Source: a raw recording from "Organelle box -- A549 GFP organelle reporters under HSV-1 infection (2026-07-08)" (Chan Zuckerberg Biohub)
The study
Live A549 human lung adenocarcinoma cells, each well carrying one GFP-tagged organelle marker, are left uninfected or given mCherry-tagged herpes simplex virus 1 (HSV-1) at MOI 3 and imaged on a spinning-disk confocal every 3 h.

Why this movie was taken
It is one of many fields in a collection pairing organelle reporters with label-free phase, viral signal and nuclei, with and without virus. Here the marker is PEX3 and virus was added; this marker has 32 infected fields (wells B4, C4) and 18 uninfected fields (A4, D4). The field was not chosen for what it shows and may be uneventful. Top left: GFP-PEX3 (peroxisomes), maximum projection that may not span the whole cell depth. Top right: phase reconstructed from brightfield, one plane. Bottom left: viral mCherry, which fills infected cells, one plane. Bottom right: Hoechst (DNA), one plane. Seven frames at 0, 3, 6, 9, 12, 15 and 18 h after virus addition; 0.351 µm per pixel. Fluorescence is shown at gamma 0.7 with fixed contrast and can saturate; bleaching, drift and focus are uncorrected. Cells can move, divide or detach unseen between frames.

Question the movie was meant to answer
Do peroxisomes, cell shape, nuclei and viral signal change over 18 h after HSV-1 is added, and if so when and in which cells?

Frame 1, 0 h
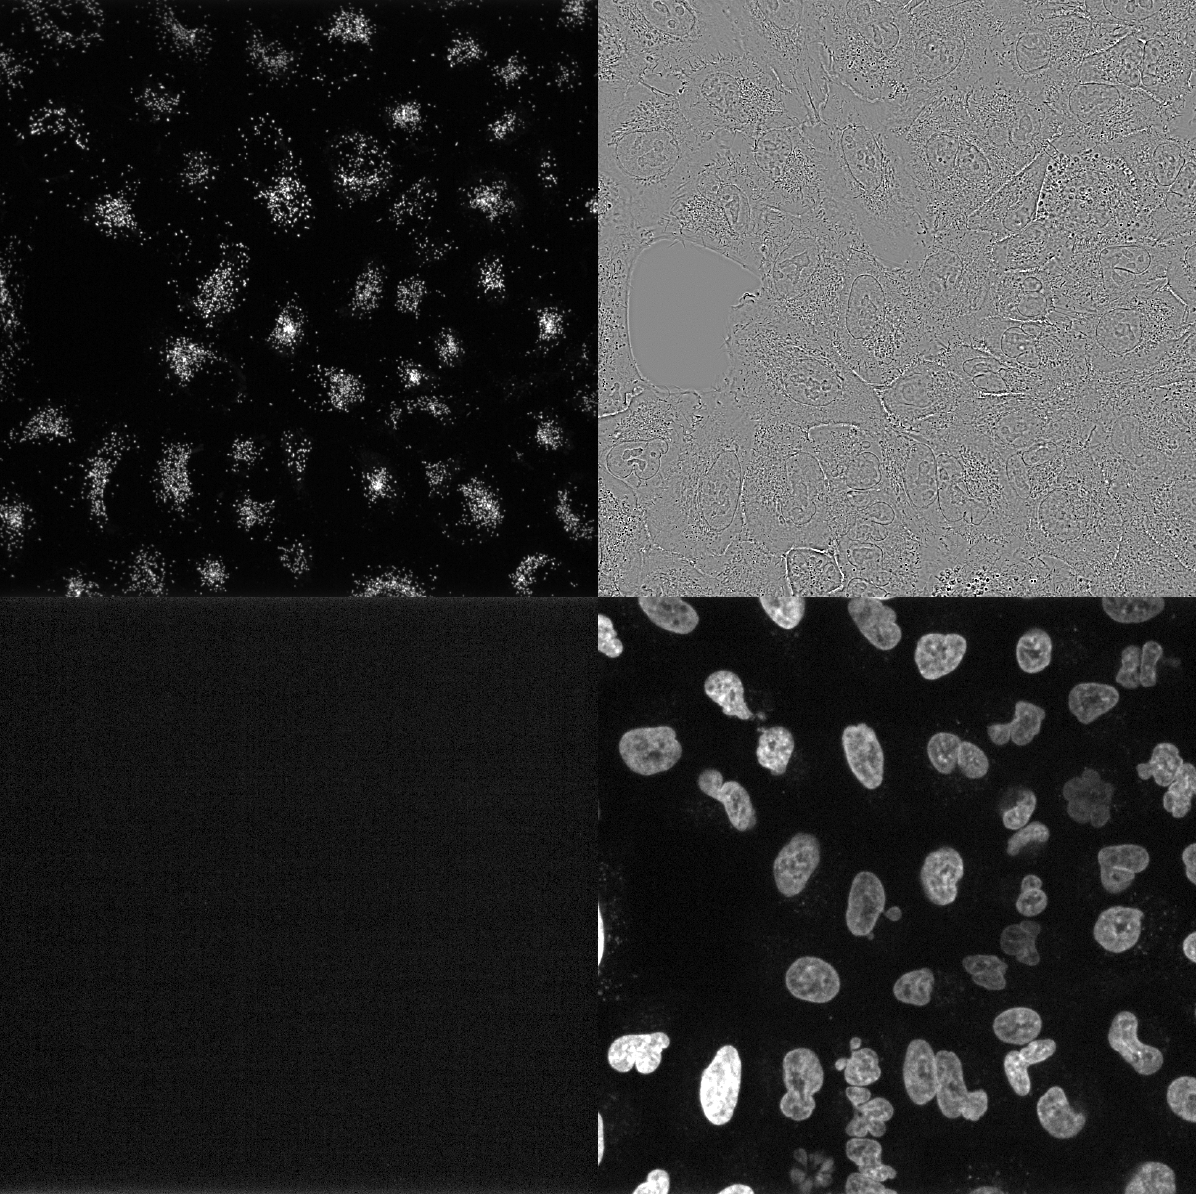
These A549 lung epithelial cells form a nearly continuous sheet, and GFP-PEX3 marks their peroxisomes. PEX3 sits in the peroxisomal membrane and helps insert other membrane proteins. Peroxisomes shorten very-long-chain fatty acids, make plasmalogen precursors, handle peroxide and carry some of the antiviral adaptor MAVS.

In other work, HSV-1 capsids ride microtubules to nuclear pores and release DNA into the nucleus, where replication compartments grow and push host chromatin aside. HSV-1 has also been reported to raise peroxisome numbers, probably to supply lipid for virion envelopes. The experiment asks whether peroxisomes, nuclei and cell shape change as mCherry reports viral gene expression.

At 0 h no cell shows mCherry above background, as expected before viral proteins accumulate; this does not tell us which cells have taken up virus. The cells are flat and spread, with one cell-free gap in the sheet. Their peroxisomes are separate puncta gathered around nuclei, tightly in some cells and loosely in others, probably following microtubule organisation. Chromatin is textured and fills the nuclei, without obvious marginalisation. Several nuclei are already lobed or accompanied by small DNA bodies, probably micronuclei, so irregular nuclear shape alone cannot later be read as viral damage.

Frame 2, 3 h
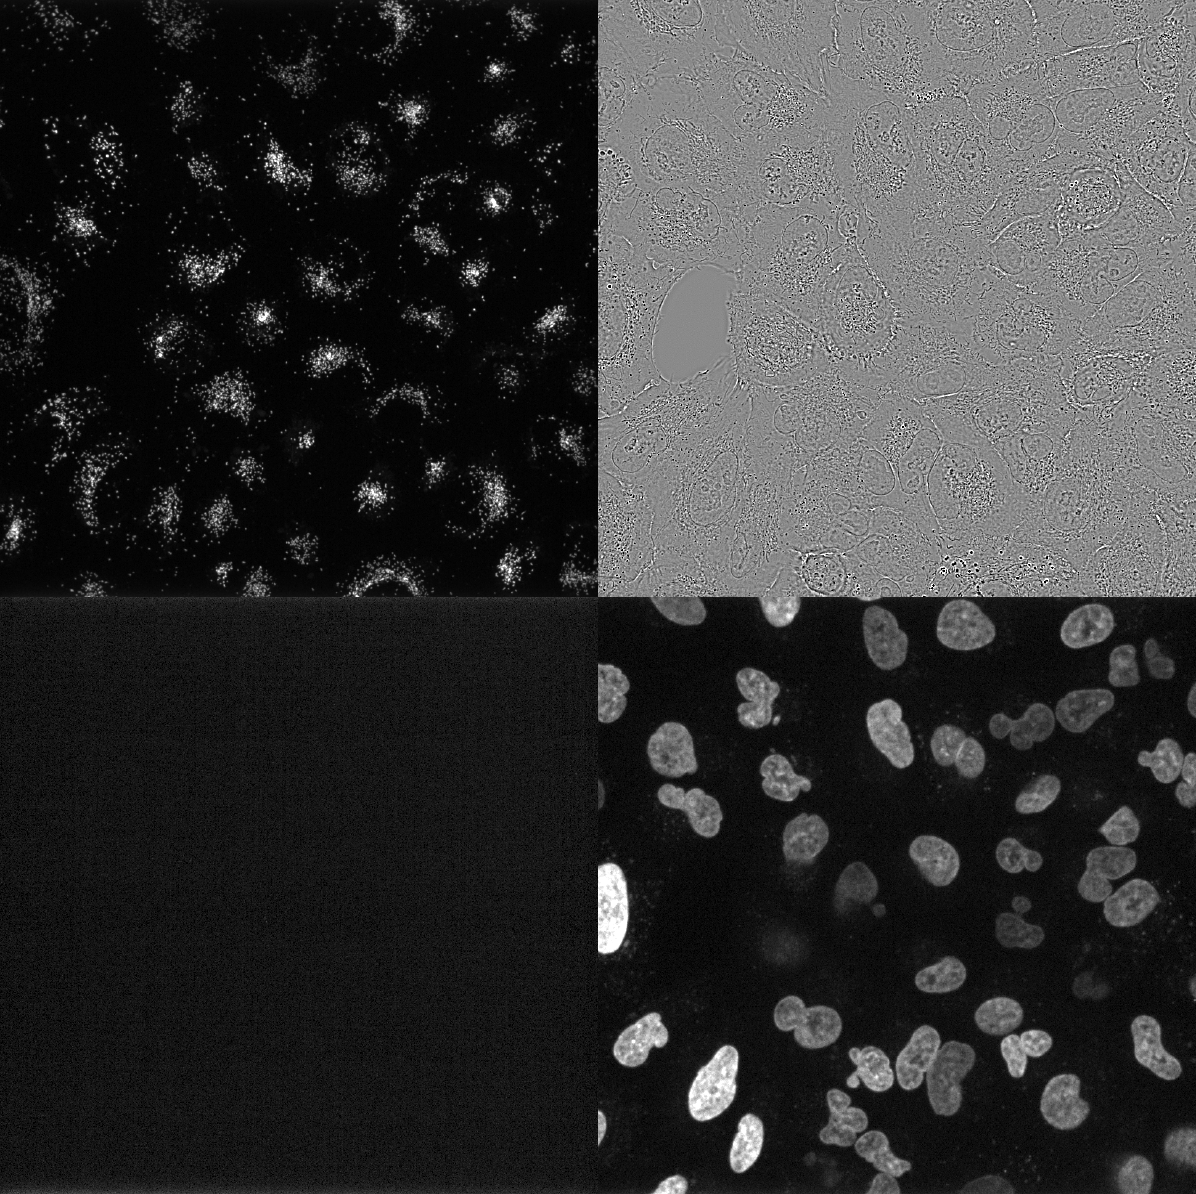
The sheet is still behaving largely like a healthy, motile epithelium, with no detectable viral expression. Cells bordering the gap have spread or crept inward, leaving it at roughly half its former area, so adhesion and actin-driven movement still work. mCherry remains at background in every cell. In other work, HSV-1 immediate-early genes are usually active by 3 h, so infection may be under way before enough reporter accumulates and matures to be seen.

A few cells, including two beside the gap, now look compact and granular, one with a scalloped edge. Their nuclei are dim and blurred, probably because the cells thickened and carried their DNA out of the single imaging plane. Early infection could cause this, but so could crowding, migration or preparation for division.

Elsewhere chromatin stays textured without clear marginalisation, and lobed nuclei persist. Peroxisomes remain separate perinuclear puncta; individual clusters have tightened, loosened or curved around nuclei, with no consistent rise in number.

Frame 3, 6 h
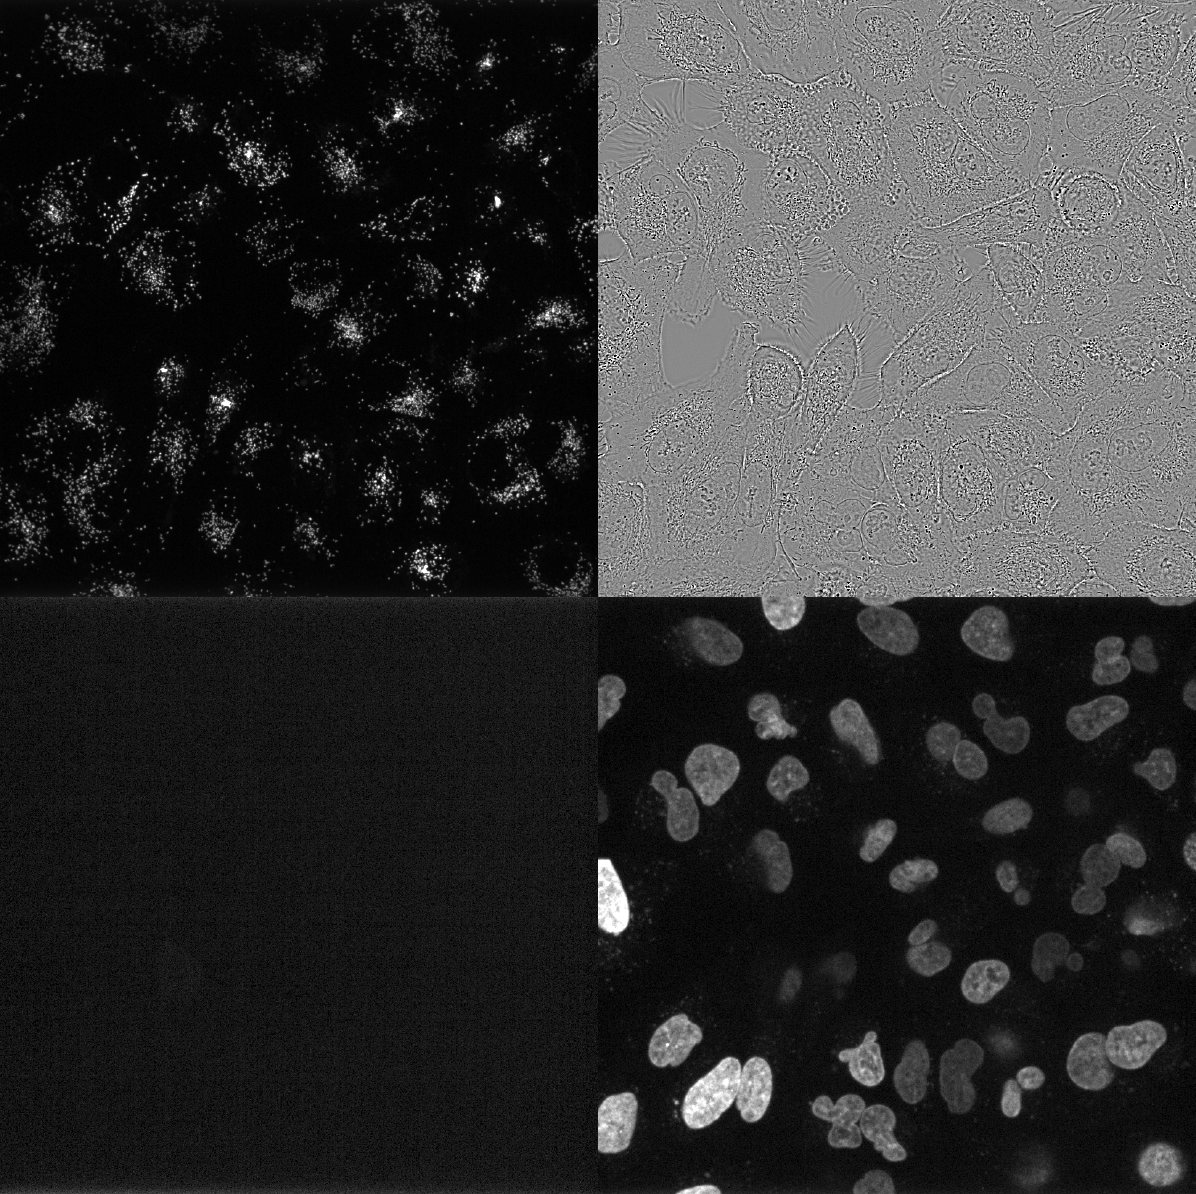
The sheet has begun to pull apart. The original gap still narrows a little, but cells around it have shrunk and drawn back, opening new spaces between neighbours and leaving comb-like retraction fibres, thin membrane tethers still anchored where the cell edge used to be. Contraction or weakened cell-cell adhesion probably drives this. Uninfected sheets in the same experiment stay closed or keep closing over these hours, so infection is a likelier cause than handling or ordinary migration, although almost no cell yet reports it.

The first hint of viral expression is a barely detectable mCherry patch over a compact, thick-edged cell beside the gap, probably one of those already compact at 3 h. This strengthens infection as an explanation there. Its neighbours also retract without detectable mCherry, so shape change may precede the reporter.

Peroxisomes stay mostly punctate, looser in several cells, but in one rounded cell without visible mCherry they are packed into a dense clump. Some nuclei look dimmer and smoother, without clear marginalisation; Hoechst also fades in uninfected nuclei, so dimming alone is not a viral sign.

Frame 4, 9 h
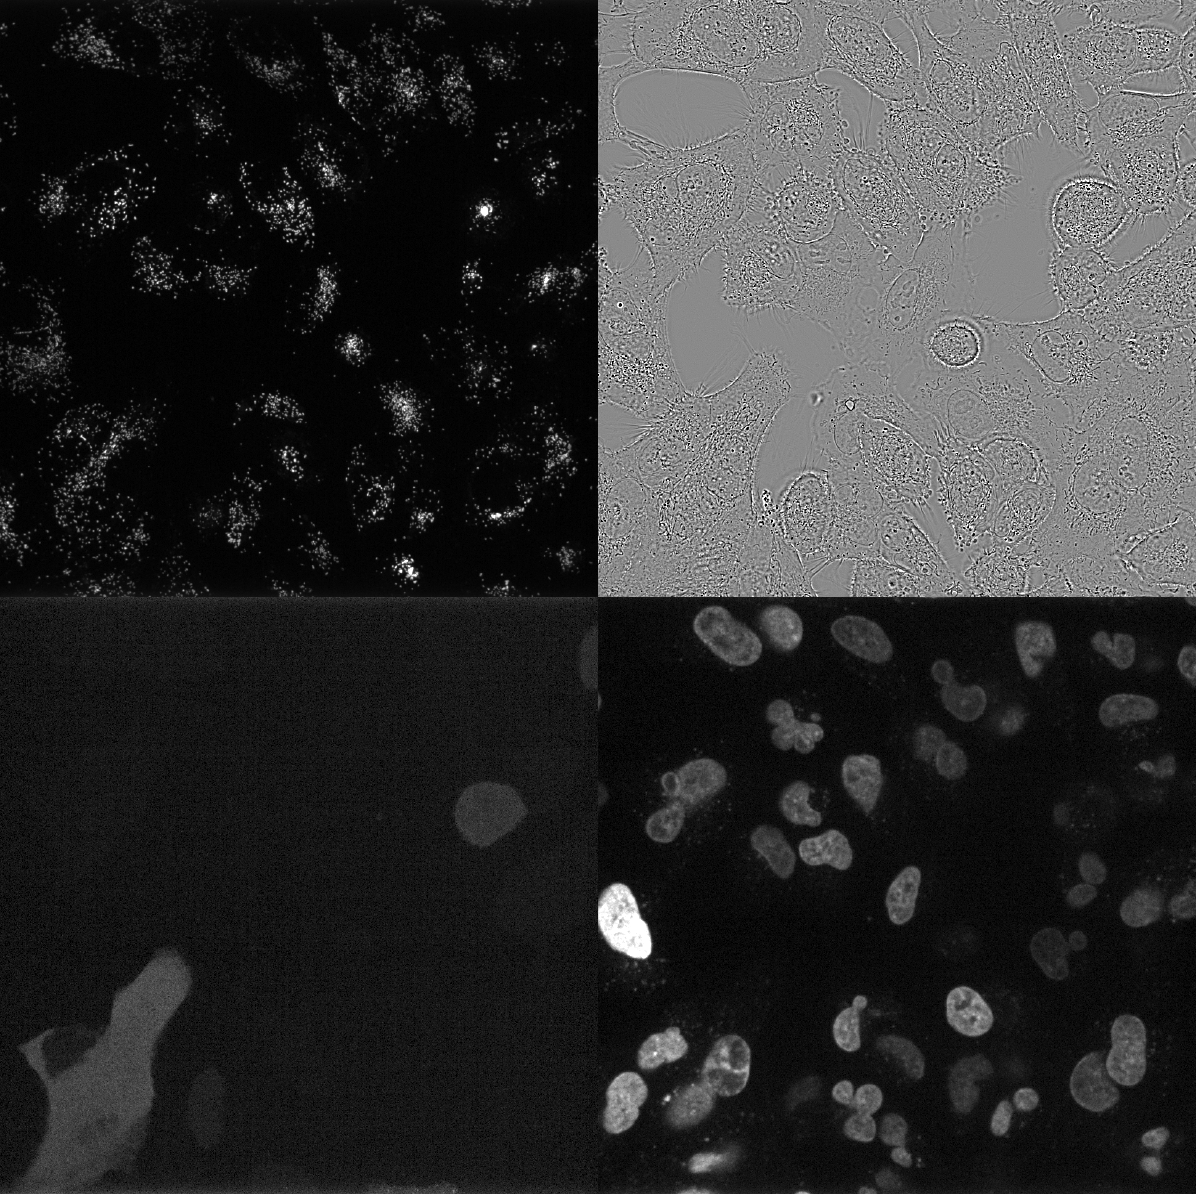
Viral expression has become unmistakable in about half a dozen cells, and a similar number carry only a trace. The brightest mCherry fills a large cell that stays flat and reaches into the gap. Within its outline, one nucleus now has big Hoechst-poor areas separated by bright chromatin bands, probably viral replication compartments pushing host chromatin aside; a second nucleus appears to lie in the same cell, which could be binucleate or fused.

The cell with clumped peroxisomes at 6 h has rounded further and now carries mCherry, so there rounding preceded detectable reporter. Another small cell has rounded with mCherry at the limit of detection, while several trace-positive cells stay spread. Rounding therefore does not track reporter level.

Peroxisomes follow shape more than mCherry: puncta remain scattered in the bright flat cell but packed in the rounded ones. Total GFP-PEX3 signal has dropped by about a fifth since 6 h, while uninfected fields held nearly steady, so bleaching alone is a poor explanation.

The sheet keeps opening, with cell-free space rising from about 1% to 8% and gaps fringed by retraction fibres, probably as adhesion weakens. Some other nuclei show brighter rims, but uninfected nuclei do too, so these are not yet evidence of marginalisation.

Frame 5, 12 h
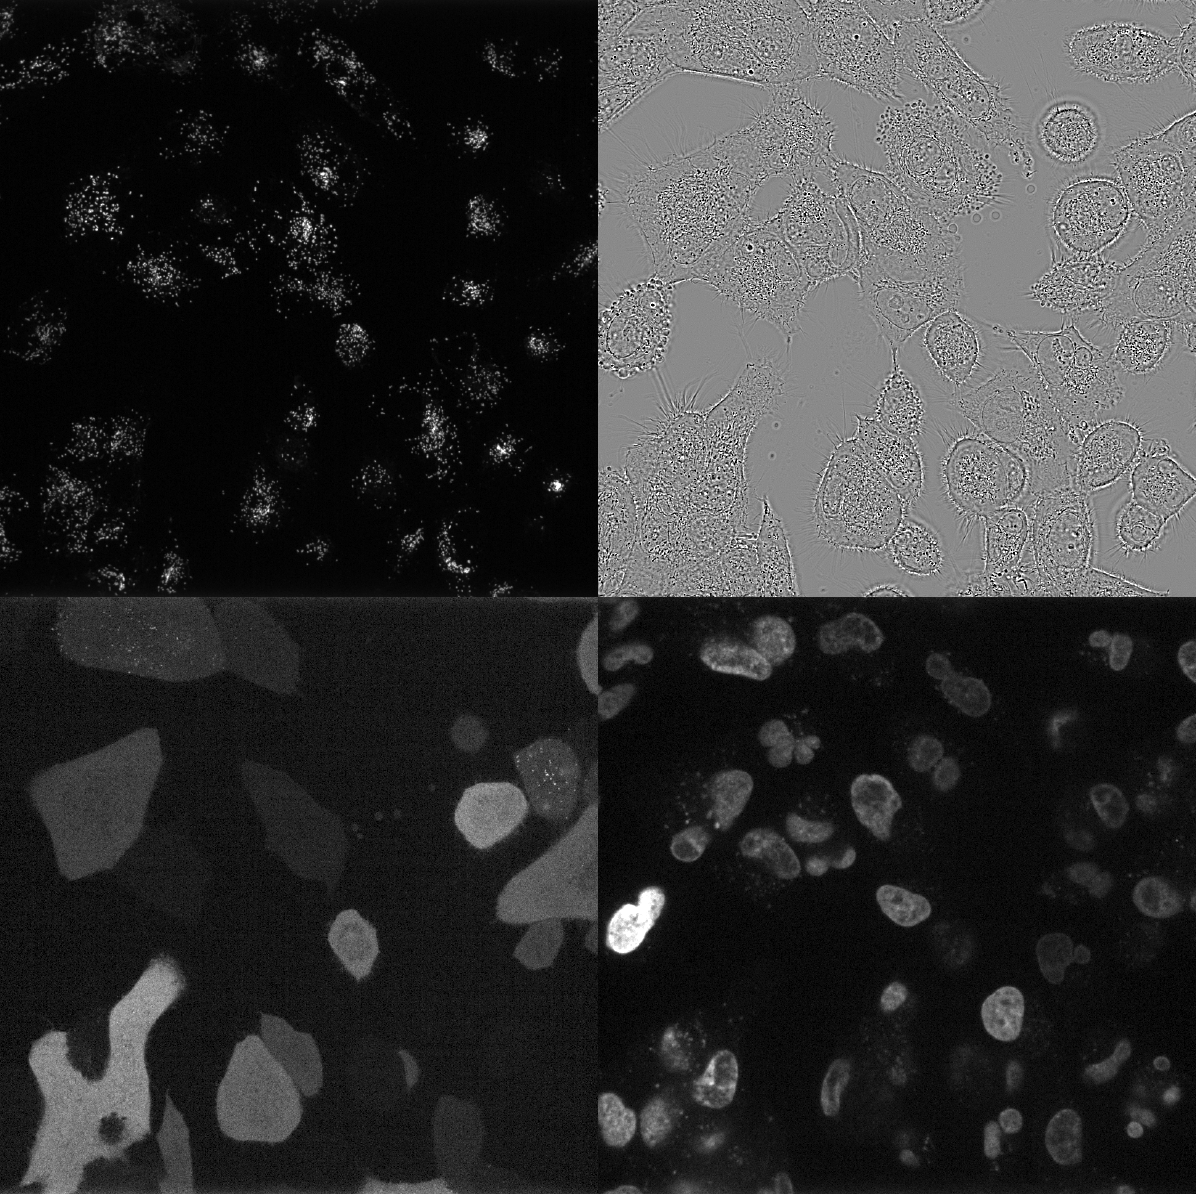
Viral expression now shows in well over a dozen cells. Several of them, including the large flat cell with bright puncta, already carried a trace at 9 h, so much of the apparent spread is uneven progress of infections already under way. In other work with an mCherry HSV-1 at MOI 5, reporter onset varied between cells by more than 3 h (PMC5671993); cell-to-cell spread cannot be excluded. The brightest flat cell brightens further, wrapped around an mCherry-poor neighbour. Both cells already rounded at 9 h brighten, one from a bare trace.

mCherry puncta have appeared in two cells, perhaps vesicle-held reporter or viral assemblies.

Several nuclei in weakly or moderately mCherry-positive cells now have broad Hoechst-poor areas with chromatin at the rim or in bands, unlike the textured nuclei of uninfected cells. Growing replication compartments are the probable cause.

Many cells have contracted, some almost isolated by retraction fibres, and cell-free space has doubled to about 17%. Some contracted cells remain mCherry-negative. One has a very bright nucleus, but that nucleus was as bright while its cell was flat, so brightness says nothing about death.

Peroxisomes stay punctate. Their total GFP-PEX3 signal falls further, and neither number nor brightness rises. Clusters tighten in some contracting cells, but both earlier dense clumps have loosened, one inside a still-round cell.

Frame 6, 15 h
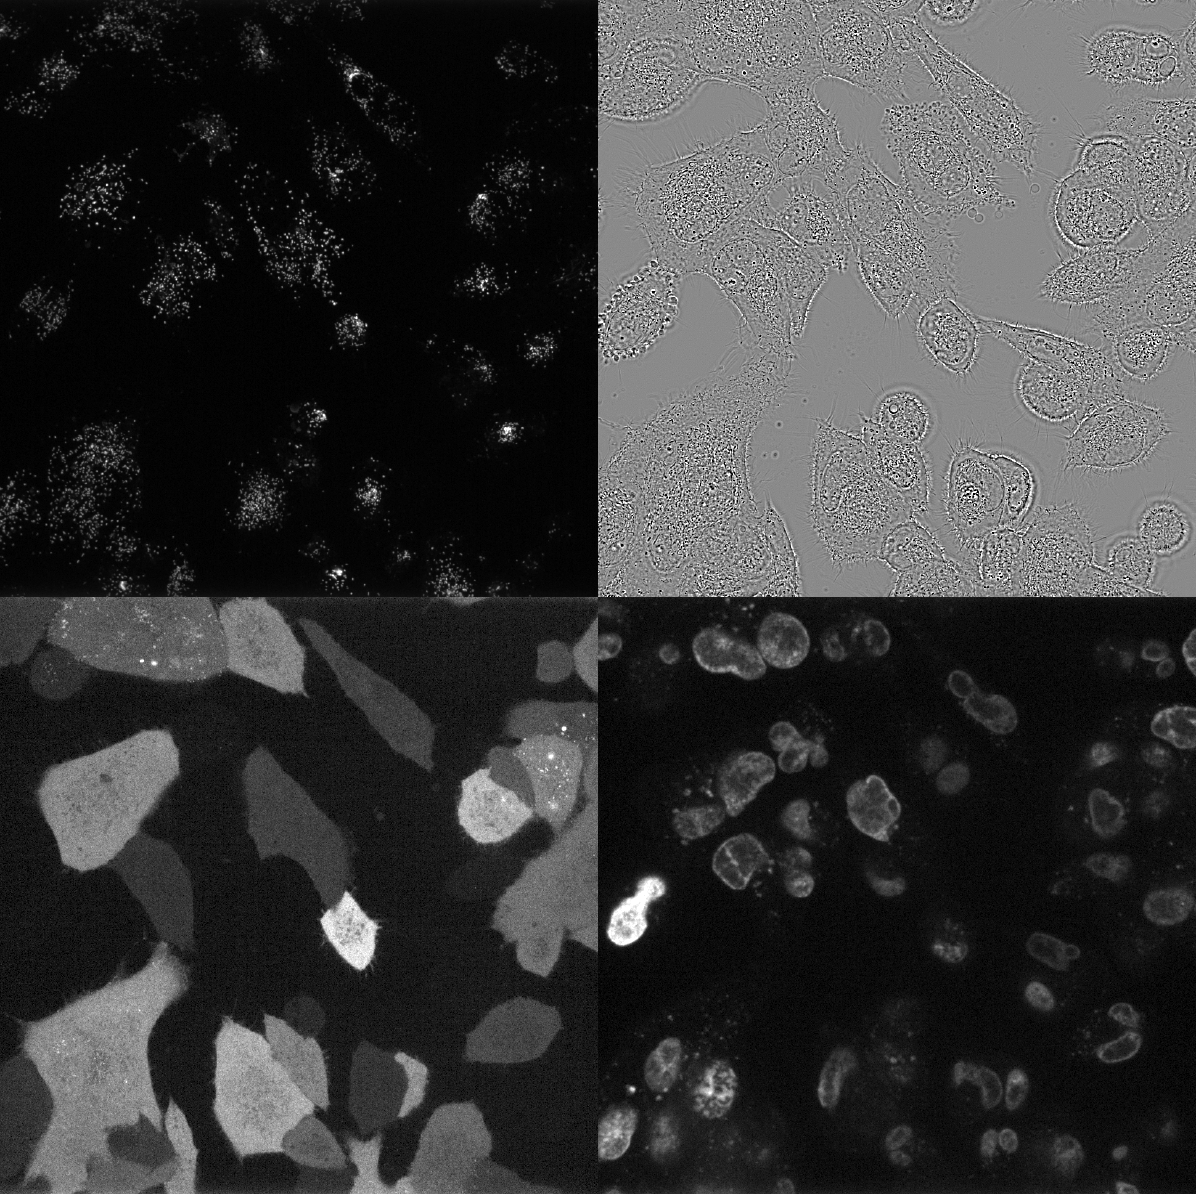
Viral expression is now rising across most of the sheet: cells that were faint at 12 h are much brighter and several previously negative cells have turned mCherry-positive, still at very unequal levels. One small contracted cell has become the brightest.

The large flat cell has probably fused with the neighbour it wrapped around. mCherry now fills that notch at the same level as the rest of the cell, the mCherry-filled area has grown by roughly 40%, and peroxisomes scatter across the shared area. Its brightness barely rises while many other cells brighten strongly, which could reflect sharing of reporter with a weakly expressing partner. Of two touching cells at the edge of the field, the dimmer has nearly caught up with the brighter; that could be fusion, but independent brightening would look the same. HSV-1 glycoproteins can drive fusion, but overlap or spreading is not excluded.

More nuclei have chromatin confined to rims or bands, and one in the large flat cell is broken into clumps, fitting expanding replication compartments. The very bright nucleus persists in a cell still without mCherry; having been bright from the start, it probably holds more DNA or dye.

The mCherry puncta in the two cells have brightened and multiplied. Sheet opening has nearly stopped, at about 18% cell-free. Peroxisomes stay punctate, loosening in some cells, without an increase.

